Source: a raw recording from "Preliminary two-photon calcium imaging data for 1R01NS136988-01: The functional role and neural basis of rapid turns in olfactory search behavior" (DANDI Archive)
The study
In the fly's central complex, GLNO neurons relay self-motion information through the paired noduli to the EPG compass neurons, which track heading. The authors image GLNO neurons in tethered flying Drosophila during mechanical or visual stimulation simulating rotation at different speeds, to study how mechanosensation contributes to estimating self-rotation during rapid flight turns (saccades).

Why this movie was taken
It is one of many recordings in the collection, from a mechanosensory session; it was not chosen for what it shows. The fly is a 3-day-old female (sub-14), UAS-GCaMP7f;UAS-tdTomato x Gal4-R76E11. The two noduli lie one above the other; which is the fly's left is not stated. Left panel: GCaMP7f, brighter with calcium. Right panel: tdTomato, an activity-independent reference, same field. The file's channel labels appear swapped, so this assignment is inferred. Raw rate about 15.7 Hz, 6 frames averaged, so about 0.38 s per frame; 59.69 s excerpt from the middle of a longer recording. Background subtracted, lightly smoothed, fixed contrast per panel; motion and bleaching not corrected. Stimulus times and wing movements are not in the file; scale not recorded; the picture may be rotated or mirrored.

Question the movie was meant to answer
Does GLNO calcium in each nodulus change during mechanosensory stimulation in flight, and if so, how do the two sides compare?

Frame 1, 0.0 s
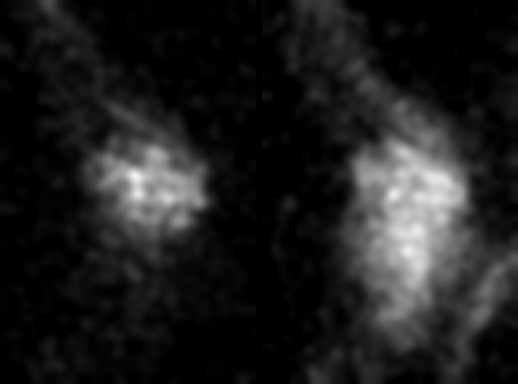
GLNO neurons appear to be in an asymmetric state: calcium is high in their terminals in the upper nodulus and low in the lower one. GCaMP7f fluorescence there is strong and patchy, probably from clustered terminals, but barely above background in the lower nodulus. tdTomato fills both noduli at fairly similar levels, so missing or out-of-plane neurites cannot easily explain the difference. Unequal GCaMP expression still could, and so could a lasting difference in resting calcium.

These neurons collect signals outside the noduli, in the lateral accessory lobe and gall, and send axons into the paired noduli. A faint neurite bundle joins the upper nodulus, clearer in tdTomato, and probably carries some of these axons. From other work, noduli inputs reach PEN neurons, which shift the EPG activity bump around the compass as the fly turns. Opposite turns should therefore weight the two sides differently, making the left-right balance a candidate signal for rotation direction and speed.

The experiment asks whether mechanosensory input in flight changes that balance. A single frame cannot tell a turn-related response from a standing bias, and stimulus timing is unknown. The useful test is whether either nodulus changes its GCaMP signal while tdTomato stays steady.

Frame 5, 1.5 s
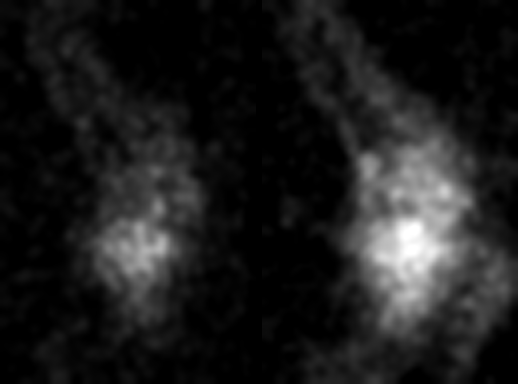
The balance of GLNO calcium is switching between the two noduli within a few hundred milliseconds, so the asymmetry is not a standing bias. GCaMP7f fluorescence in the upper nodulus roughly halves by 0.4 s while the lower one rises to about equal it. The upper terminals lead again at 0.8 and 1.1 s, and by 1.5 s the lower nodulus clearly dominates, at about three times its 0.0 s level. This weakens my earlier suggestion that unequal GCaMP expression explains the dim lower nodulus.

tdTomato persists in both noduli but brightens somewhat in the lower one and dims in the upper. Each side's tdTomato follows its own GCaMP7f, as expected if some GCaMP7f emission leaks into that channel, so it is poor evidence of tissue movement. A full reversal of GCaMP7f, especially between 1.1 and 1.5 s, is most simply a real exchange of calcium.

Opposite changes suggest that one side's GLNO neurons gain drive as the other side loses it, perhaps through opposing left-right inputs or mutual inhibition. The fall is fast enough to need prompt calcium clearance once firing drops. Alternating rotation signals would fit: PEN neurons, their targets, flip-flop between the noduli as walking flies turn (PMC5440168). Whether these come from the stimulus or the fly's own turns is unknown.

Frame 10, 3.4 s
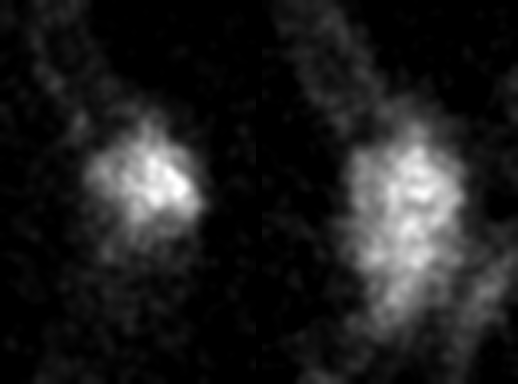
GLNO calcium swings back to the upper nodulus after the lower one has held the lead for more than a second. From 1.5 to 2.3 s GCaMP7f in the lower nodulus declines only slightly and stays nearly twice as bright as the upper. The exchange then takes about three frames: the two are close to equal at 2.7 s, the upper side is ahead by 3.1 s, and at 3.4 s it surges, bright along one flank, as the lower one drops to roughly a third of its 2.3 s level.

The lower side falls as the upper rises, frame by frame, which is what opposed inputs or mutual inhibition would give. The early steps are gradual and the last is abrupt, so the underlying signal looks graded. A turn signal that reverses direction would fit, though its source is unknown.

tdTomato shifts mildly the same way, probably because GCaMP7f leaks into its channel. The lower nodulus remains clearly labelled while its GCaMP7f signal nearly disappears, so that loss of calcium is probably real.

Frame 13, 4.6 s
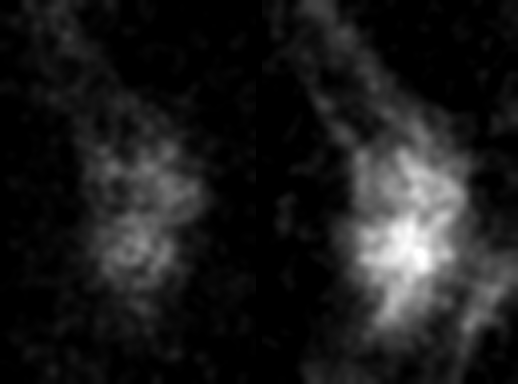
The GLNO drive to the upper nodulus is ending, and the two sides return to about equal brightness. GCaMP7f fluorescence in the upper terminals stays high through 3.8 s, dims to about 80% of its 3.4 s level by 4.2 s, then halves to a patchy remnant by 4.6 s. tdTomato there stays clearly visible, so most of this loss is a real fall in calcium. The decline spans two or three frames, as expected if firing drops and calcium is cleared while the indicator unbinds, so firing may have fallen earlier than the fluorescence shows.

The lower nodulus stays near background until 4.2 s, then roughly doubles to match the upper one at 4.6 s. The large upper fall and the lower rise share the same frame, so neither side clearly leads. tdTomato in the lower nodulus brightens only by about an eighth, by an amount that leaked GCaMP7f would largely account for, so the calcium gain is probably real. Opposed inputs or release from inhibition would fit. Without stimulus or wing records, a finished turn and a changed stimulus remain equally possible.

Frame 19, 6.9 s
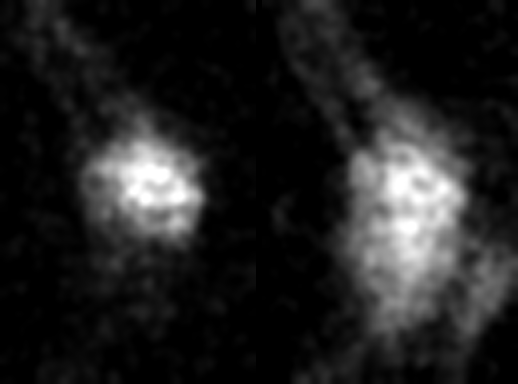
GLNO neurons supplying the upper nodulus are strongly driven again, in an uneven climb and not from complete rest. GCaMP7f shows a slight lower-side lead at 5.0 s that is gone by 5.4 s. The upper terminals then rise to more than half of the coming surge at 5.7 s, slip back at 6.1 s, brighten in patches at 6.5 s and surge across most of the nodulus at 6.9 s. The lower side slips from 5.0 s onward and is lowest, near background, in the surge frame.

This resembles 3.4 s: strong upper drive comes with low calcium on the other side. Because the lower signal already sags during the weaker upper rise, the opposition looks graded, as if a changing turn signal shifts drive from one side to the other, or one side's activity suppresses the other's. tdTomato also shifts mildly toward the upper nodulus, probably from leaked GCaMP7f, but the lower one stays well labelled, so its low calcium is probably real.

The upper side was also high at 0 s, but with the partial rise at 5.7 s the spacing is not regular enough to tell a repeating stimulus from spontaneous turns.

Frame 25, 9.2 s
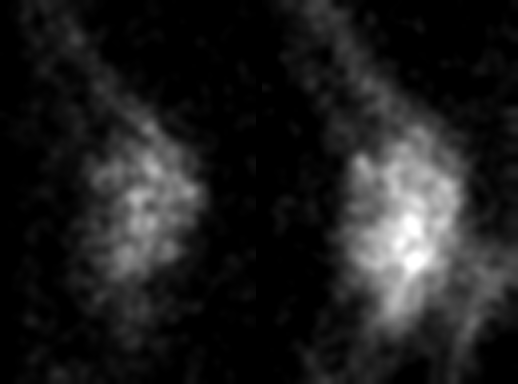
GLNO drive to the upper nodulus comes in two pulses here, then both sides head back toward similar brightness. The upper terminals' GCaMP7f dims to about three quarters by 8.0 s without reaching rest, while the lower nodulus regains a modest signal from 7.3 s. At 8.4 s the upper side surges again and the lower drops to near background; this holds at 8.8 s, then the upper signal falls by about 40% at 9.2 s as the lower one recovers to more than double. The upper is still somewhat ahead.

This third pairing of an upper surge with lower-side loss strengthens the case for opposed inputs or inhibition. The lower side now recovers while the upper is still bright at 7.3 s, so the balance looks graded, not all-or-none. Brief turn signals, imposed or self-generated, would fit. Surges only 1.5 s apart show that any 3.5 s spacing is not a fixed repeat.

tdTomato favours the upper side at 8.4 s and the lower at 9.2 s, following calcium as leaked GCaMP7f would, and the lower nodulus stays labelled when its GCaMP7f nearly vanishes.

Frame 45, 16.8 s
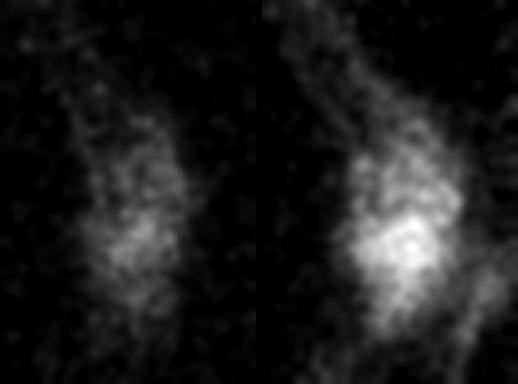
GLNO activity trades between the two noduli through this interval, with the upper side switching on and off and the lower side having a clear episode of its own. The upper terminals' GCaMP7f is high at 10.3 s and then falls to about a third. The lower nodulus rises from 11.1 s and leads by well over half through 11.5–12.2 s, at roughly four times its level at 8.8 s. The upper side then holds a high episode from 12.6 to 14.2 s with the lower near background, dips at 14.9 s, is bright again at 15.3–15.7 s, and drops at 16.0 s as the lower side doubles and takes a modest lead through 16.8 s.

The lower side's brightest state is dimmer than an upper surge in absolute terms, but proportionally its change is as large. Unequal expression or optical access could set the absolute difference. Alternating turn signals, imposed or self-generated, would fit.

The same flank and patches brighten in successive upper surges, but they are also where tdTomato is densest, so they show where terminals are packed and not which are re-recruited.

tdTomato in the lower nodulus brightens when its GCaMP7f leads, as leakage between channels predicts.

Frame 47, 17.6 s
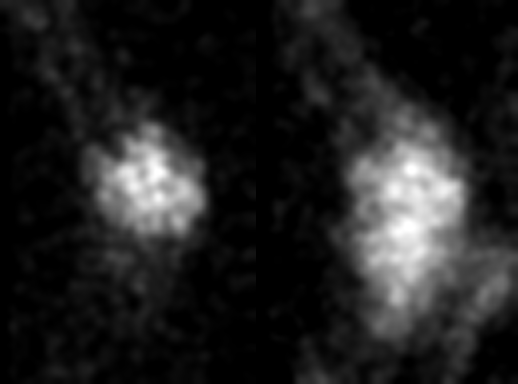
GLNO terminals in the upper nodulus are being driven again, and this time the onset is spread over two frames. GCaMP7f first rises in scattered patches and along one flank at 17.2 s, then fills most of the nodulus by 17.6 s. As connectomes show only a few GLNO neurons per side (four in total, PMC9477501), the patches are probably bouton clusters of the same cells. They follow the density of tdTomato labelling, so they give no sign that calcium enters some boutons first.

The lower nodulus dims only partly at 17.2 s and nears background at 17.6 s. Its loss therefore need not be complete before the upper side activates. Inhibition linked to the active side, or opposed inputs arriving together, would fit, with slow indicator decay stretching the fall.

tdTomato also brightens in the upper nodulus, in the pattern of the GCaMP7f rise, so this is probably GCaMP7f leaking into that channel. The lower nodulus stays strongly labelled, which makes its calcium drop convincing. Whether an imposed rotation or the fly's own turn caused this is still unknown.

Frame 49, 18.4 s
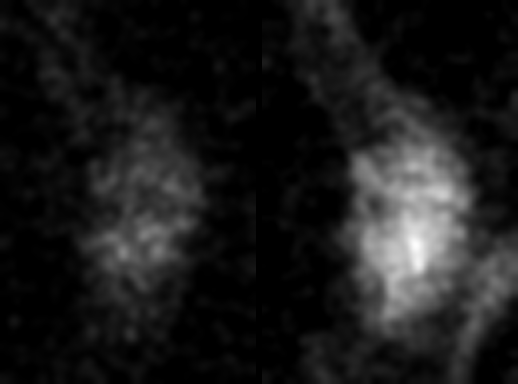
GLNO drive to the upper nodulus shuts off again, and the lower side's activity returns as it does. The upper terminals' GCaMP7f loses roughly half its brightness by 18.0 s and is faint by 18.4 s. The lower nodulus doubles by 18.0 s, regaining most of its 16.8 s signal, then changes little and ends slightly ahead. No large overshoot follows, as expected if inhibition is lifted or a lost input comes back.

Recovery begins while the upper side is still falling. Each frame averages about 0.38 s, so the order of the two firing changes cannot be resolved.

tdTomato dims somewhat in the upper nodulus, far less than GCaMP7f does. The lower nodulus was already strongly labelled at 17.6 s, so movement is unlikely to explain its calcium recovery. The drive was brief, about a second, which fits a short turn signal, imposed or self-generated.

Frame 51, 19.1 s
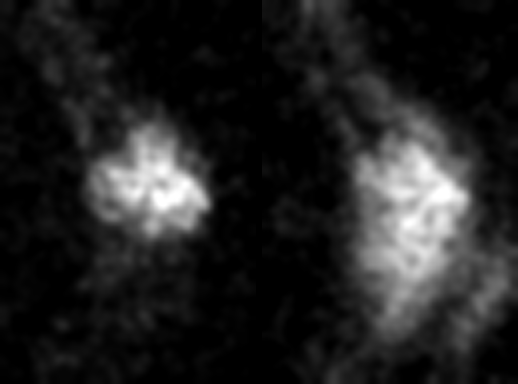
GLNO neurons supplying the upper nodulus are re-excited almost as soon as their last pulse ended, so their input pathway shows no obvious fatigue after about a second of drive. From the faint state at 18.4 s, the upper terminals' GCaMP7f rises in patches at 18.7 s and reaches a strong surge by 19.1 s, about 1.5 s after the bright frame at 17.6 s. That matches the spacing of the 6.9 and 8.4 s pulses, which could reflect a repeating stimulus or repeated turns.

The lower nodulus again loses its signal in step, dimming partly and then falling to near background while its tdTomato remains clear. This repeats the graded opposition seen at 17.2–17.6 s, so suppression or a lost input remains likely.

The flank where GCaMP7f is strongest is also where tdTomato labelling is about a fifth denser than in the rest of the nodulus. The flank's prominence therefore mostly reflects densely packed terminals, and says little about where calcium enters most strongly.

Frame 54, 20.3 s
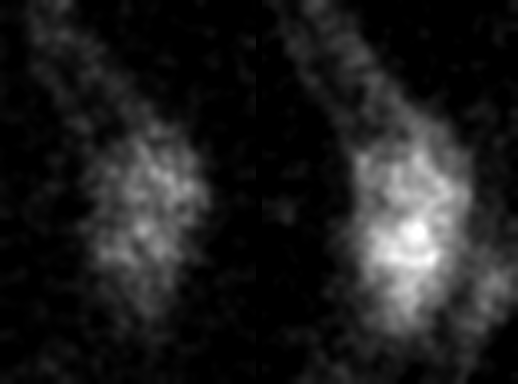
GLNO drive to the upper nodulus is sustained for close to a second, then stops, and the two sides move back toward similar brightness. The upper terminals' GCaMP7f dims at 19.5 s, partly recovers at 19.9 s, then falls by a little under half by 20.3 s, still slightly ahead of the lower side. That plateau suggests continued or renewed firing, since indicator decay alone would give a steady decline.

The lower nodulus stays near background through the plateau, changing little at 19.5 and 19.9 s, and roughly doubles by 20.3 s as the upper drops. The two sides therefore remain opposed: the lower is held down while the upper is driven and returns when that drive ends. Opposed inputs or inhibition both fit, and indicator lag blurs the timing.

tdTomato is strong in the lower nodulus at 19.5 s, so its low calcium there looks real. The small tdTomato shift toward the lower side at 20.3 s follows the calcium change, as leaked GCaMP7f would.

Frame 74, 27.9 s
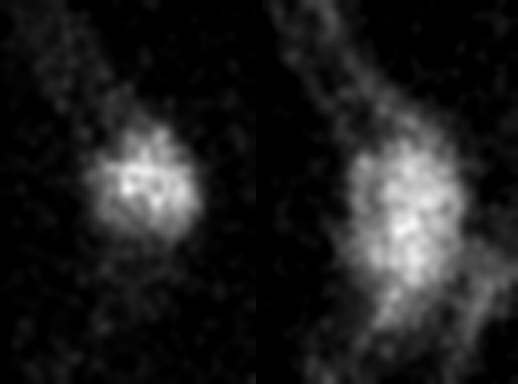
GLNO activity changes sides repeatedly here, with several upper pulses and a clear lower-side lead between them. The upper terminals' GCaMP7f surges in one frame at 21.0 s, so the moderate signal at 21.4 s is the tail of that pulse. It rises again to a smaller peak at 23.3–23.7 s, still fading at 24.1 s, and again at 24.9 s. By 25.6–26.4 s the upper side has fallen to near its floor while the lower is well ahead, at more than three times its 23.7 s level. The upper side then surges from 27.1 s and stays bright to 27.9 s as the lower falls to near background.

The lower side is already near its floor at 23.3–24.1 s, when the upper pulse is well short of the 21.0 s surge. Its calcium therefore depends on more than the size of the upper response. At 25.2 s both are moderate. Turn signals of differing strength and direction would fit, imposed or self-generated.

tdTomato shifts mildly with each side's calcium, probably through leaked GCaMP7f. The lower nodulus stays well labelled at 23.7 and 27.9 s, supporting real calcium losses there.

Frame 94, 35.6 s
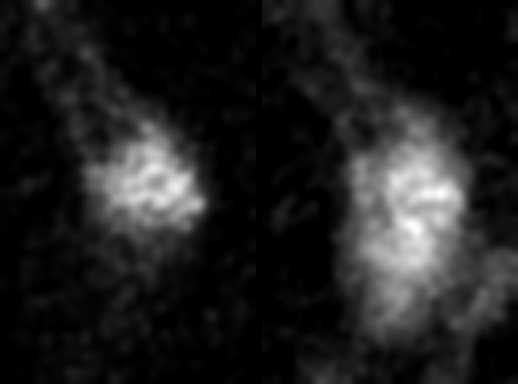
GLNO drive favours the upper nodulus in separate pulses, and strong upper calcium does not always come with silence in the lower one. The upper terminals' GCaMP7f drops to moderate at 28.7–29.1 s while the lower side stays near background. After a brief upper pulse at 29.4 s the two approach each other at 30.2–30.6 s. The upper side is high again from 31.0 to 31.8 s, dips, pulses at 32.9 s, falls back at 33.6 s, and is strongly driven from 34.4 s through 35.6 s.

During the single-frame pulse at 32.9 s the lower nodulus keeps most of its signal, and it is even slightly higher in the next frames. In the longer episode from 34.4 s it starts at a similar level and fades to near background over about a second. Brief upper drive can thus leave the lower side largely active, while sustained drive comes with its decline. Slow clearance of lower-side calcium, or inputs that are only partly opposed, would both fit.

tdTomato stays strong in the lower nodulus at 29.1, 31.8 and 35.6 s, so its low calcium then is probably real.

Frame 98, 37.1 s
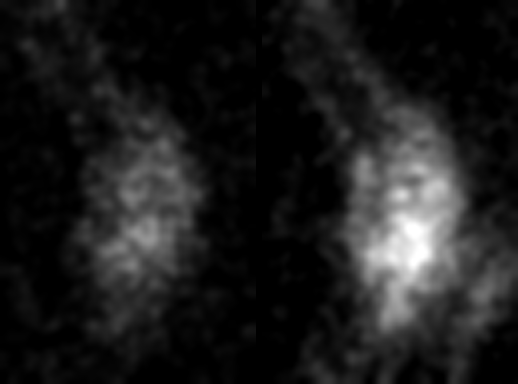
GLNO drive to the upper nodulus ends here without another pulse, and the two sides drift back to nearly equal brightness. The upper terminals' GCaMP7f holds at 36.0 s, dims clearly by 36.3 s and again by 36.7 s, then is faint by 37.1 s. This steady fall over about a second fits firing that stops or tapers off while calcium is cleared and the indicator unbinds; the two cannot be separated.

The lower nodulus stays close to background while the upper fades at 36.3 s, rises only slightly at 36.7 s, when the upper has already lost half its brightness, and roughly doubles to match it at 37.1 s. Its tdTomato is clear throughout, so the delayed recovery looks real. At 18.0 s the lower side had recovered within the first frame of the upper decline. The offset is therefore not always a simultaneous exchange, and separately timed inputs or lingering inhibition would fit.

tdTomato brightens mildly in the lower nodulus as its calcium returns, as leaked GCaMP7f would predict.

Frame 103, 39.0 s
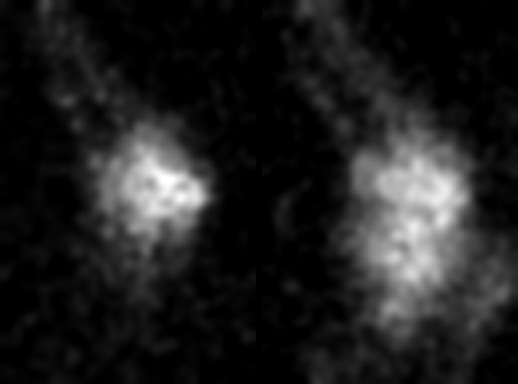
GLNO neurons of the upper nodulus step up to an intermediate level and then surge, and the lower side fades before the surge. At 37.5 s the upper terminals' GCaMP7f doubles while the lower nodulus keeps its signal or gains slightly. The upper then settles at an intermediate level from 37.9 to 38.6 s, still ahead of the lower. tdTomato also brightens in the upper nodulus at 37.5 s, about as much as leaked GCaMP7f would give, so the rise is probably real.

Over those 0.8 s the upper side is almost flat while the lower loses around 40% of its signal. Only then does the upper surge, at 39.0 s, with the lower at about half its 37.5 s level and not fully silent. Lower-side tdTomato stays strong at 38.6 s, so this early calcium loss is probably real, and indicator decay means firing probably fell earlier still. A further rise in upper output is therefore not needed to reduce the lower side. A shared upstream turn signal that withdraws drive from one side and then excites the other would fit, though delayed inhibition from the steady upper activity could too. Its source, imposed or self-generated, remains unknown.

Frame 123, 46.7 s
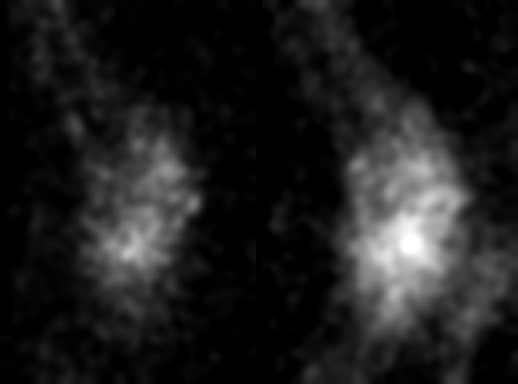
GLNO drive strongly favours the upper nodulus for most of this interval, first in fluctuating form and then as a long plateau. The upper terminals' GCaMP7f stays raised through 40.9 s, peaks at 41.3 s, dips by a third at 41.7 s, then holds high without interruption from 42.5 to 45.5 s. It loses a third at 45.9 s and is faint by 46.7 s. Indicator decay cannot hold fluorescence up for 3 s, so firing was maintained or repeatedly renewed.

The lower nodulus does not stay silent. It is near its floor at 41.3 s, yet at 42.5–43.6 s it carries about as much signal as in nearly balanced moments while the upper is close to its brightest. It then fades by half and is near background from 44.4 to 45.5 s, before the upper drive ends. Strong upper activity alone therefore does not determine lower-side calcium. Partly independent inputs, or inhibition that builds up during a long episode, would fit, whether the turn is imposed or self-generated.

Both sides end equal and weak at 46.7 s. The lower tdTomato brightens as its calcium returns, as leaked GCaMP7f would predict.

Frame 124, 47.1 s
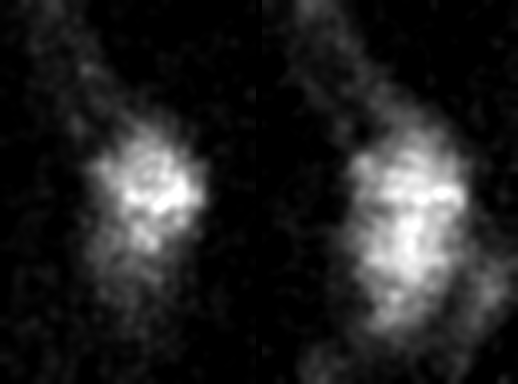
GLNO neurons supplying the upper nodulus are strongly driven again within a single 0.38 s frame, straight from the weak state at 46.7 s. The upper terminals' GCaMP7f doubles, reaching saturation in small spots along the familiar flank, so firing probably rose abruptly. This comes barely a second after the long plateau ended, which suggests little fatigue and could reflect repeated turns, imposed or self-generated.

The lower nodulus dims only slightly, by about a tenth. Some of its signal is a patch near the border that could belong to either side, but its deeper part also keeps its calcium. An abrupt stop in lower firing could still leave this residue, since calcium and the indicator clear more slowly than they rise. Alternatively, both sides are active together for a moment. Here the lower loss does not precede the surge, unlike at 39.0 s, so the order of events is not fixed.

tdTomato also brightens in the upper nodulus, in step with GCaMP7f and probably by leakage, and the lower stays strongly labelled.

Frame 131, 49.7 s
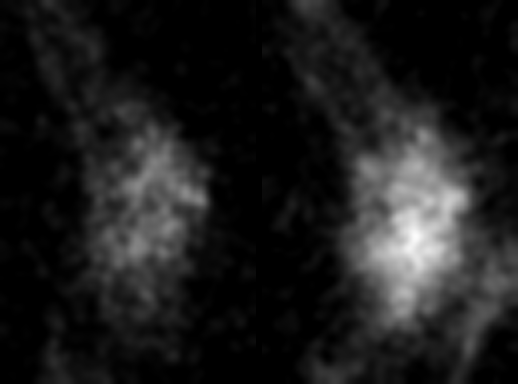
GLNO drive to the upper nodulus is held for about 2 s, then stops. The upper terminals' GCaMP7f stays strong through 49.0 s, loses about a quarter of its brightness by 49.4 s and about half by 49.7 s. Indicator decay after one burst would not give this plateau, so firing was probably maintained or renewed. A longer turn signal would fit, imposed or self-generated.

The lower nodulus falls to roughly half by 47.4–47.8 s, which supports reading part of its 47.1 s signal as residual calcium still clearing. By 48.2 s it is back at the level of nearly balanced moments, and it stays there through 49.4 s, while the upper remains within a few percent of its plateau. The lower side can therefore be active for about a second alongside strong upper drive, as at 42.5–43.6 s. This argues against steady suppression by upper output and fits inputs that are only partly opposed.

The lower nodulus stays labelled with tdTomato throughout, so its dip at 47.8 s is probably real.

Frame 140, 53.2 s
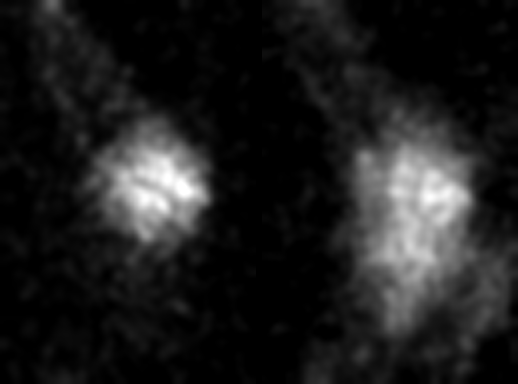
GLNO drive to the upper nodulus comes as one pulse of about a second, then a longer episode that is still running. The upper terminals' GCaMP7f is strong from 50.1 to 50.9 s, falls to only slightly above the lower side at 51.3 s, and is strong again by 51.6 s. It then holds an almost flat plateau through 53.2 s, with changes of only a few percent, so firing was probably maintained.

The lower nodulus behaves differently in the two episodes. It keeps a moderate signal through the first and recovers to its usual level at 50.9 s while the upper is still bright. In the second it falls to near background at 52.0 s and stays low at 52.8 and 53.2 s. Upper calcium is nearly the same in both, so lower-side calcium again is not set by the upper level, favouring partly independent inputs.

The lower nodulus stays labelled with tdTomato at 52.8 and 53.2 s, so its low calcium is probably real. Weak moments at 46.7, 49.7 and 51.3 s are 3.1 and 1.5 s apart, too few to show a paced stimulus.

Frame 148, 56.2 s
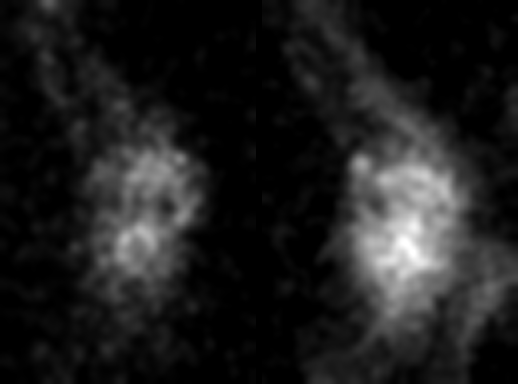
GLNO drive to the upper nodulus continues for nearly 4 s after its 51.6 s onset, longer than the roughly 2 s episode ending at 49.0 s, then stops. The upper terminals' GCaMP7f dips briefly at 53.6 s, is strong again from 53.9 through 55.4 s, drops by a quarter at 55.8 s and is weak by 56.2 s. Such a plateau needs maintained or renewed firing, so a prolonged but fluctuating turn signal or a run of merging turns would fit, imposed or self-generated.

The lower nodulus rises a little in the 53.6 s dip, stays near background through the plateau, and doubles by 55.8 s while the upper is still fading. It ends close to the upper. Unlike the plateaus at 42.5 and 48.2 s, this one keeps the lower side low almost throughout, so opposition is strong here and weak there. Clear lower tdTomato during the plateau supports truly low calcium, and its mild brightening at 55.8–56.2 s follows the calcium as leaked GCaMP7f would.

Upper calcium is strong at 54.3 s, where a 1.5 s rhythm would predict weakness, so a paced stimulus looks doubtful.

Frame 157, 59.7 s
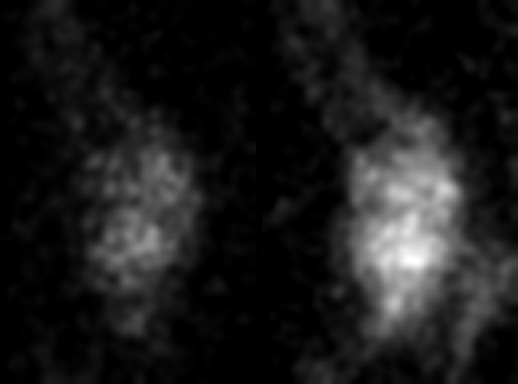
GLNO neurons give the upper nodulus one last response in two bumps, and this time the lower side is only partly reduced. From weak calcium at 56.6 s, the upper terminals' GCaMP7f doubles by 57.0–57.4 s, to about four fifths of the recent plateau, dips at 57.8 s, rises again at 58.2 s and is faint by 58.9 s. The lower nodulus loses up to a third at 57.0 s, recovers in the 57.8 s dip, and eases again at 58.2–58.5 s. It leads slightly at 58.9 s, and the two sides are equal at 59.7 s. Opposed but graded signals would fit, with a smaller turn signal sparing the lower side.

Across the excerpt, the upper side shows repeated strong responses, while the lower repeatedly falls to near background and recovers, sometimes to a clear lead. In proportion to its own range the lower side varies as much as the upper, roughly three- to fourfold, and the two usually change in opposite directions. This supports opposed modulation of both sides, with an absolute difference that could partly reflect expression. Without stimulus or wing records it cannot be assigned to mechanosensory stimulation rather than the fly's own turns.

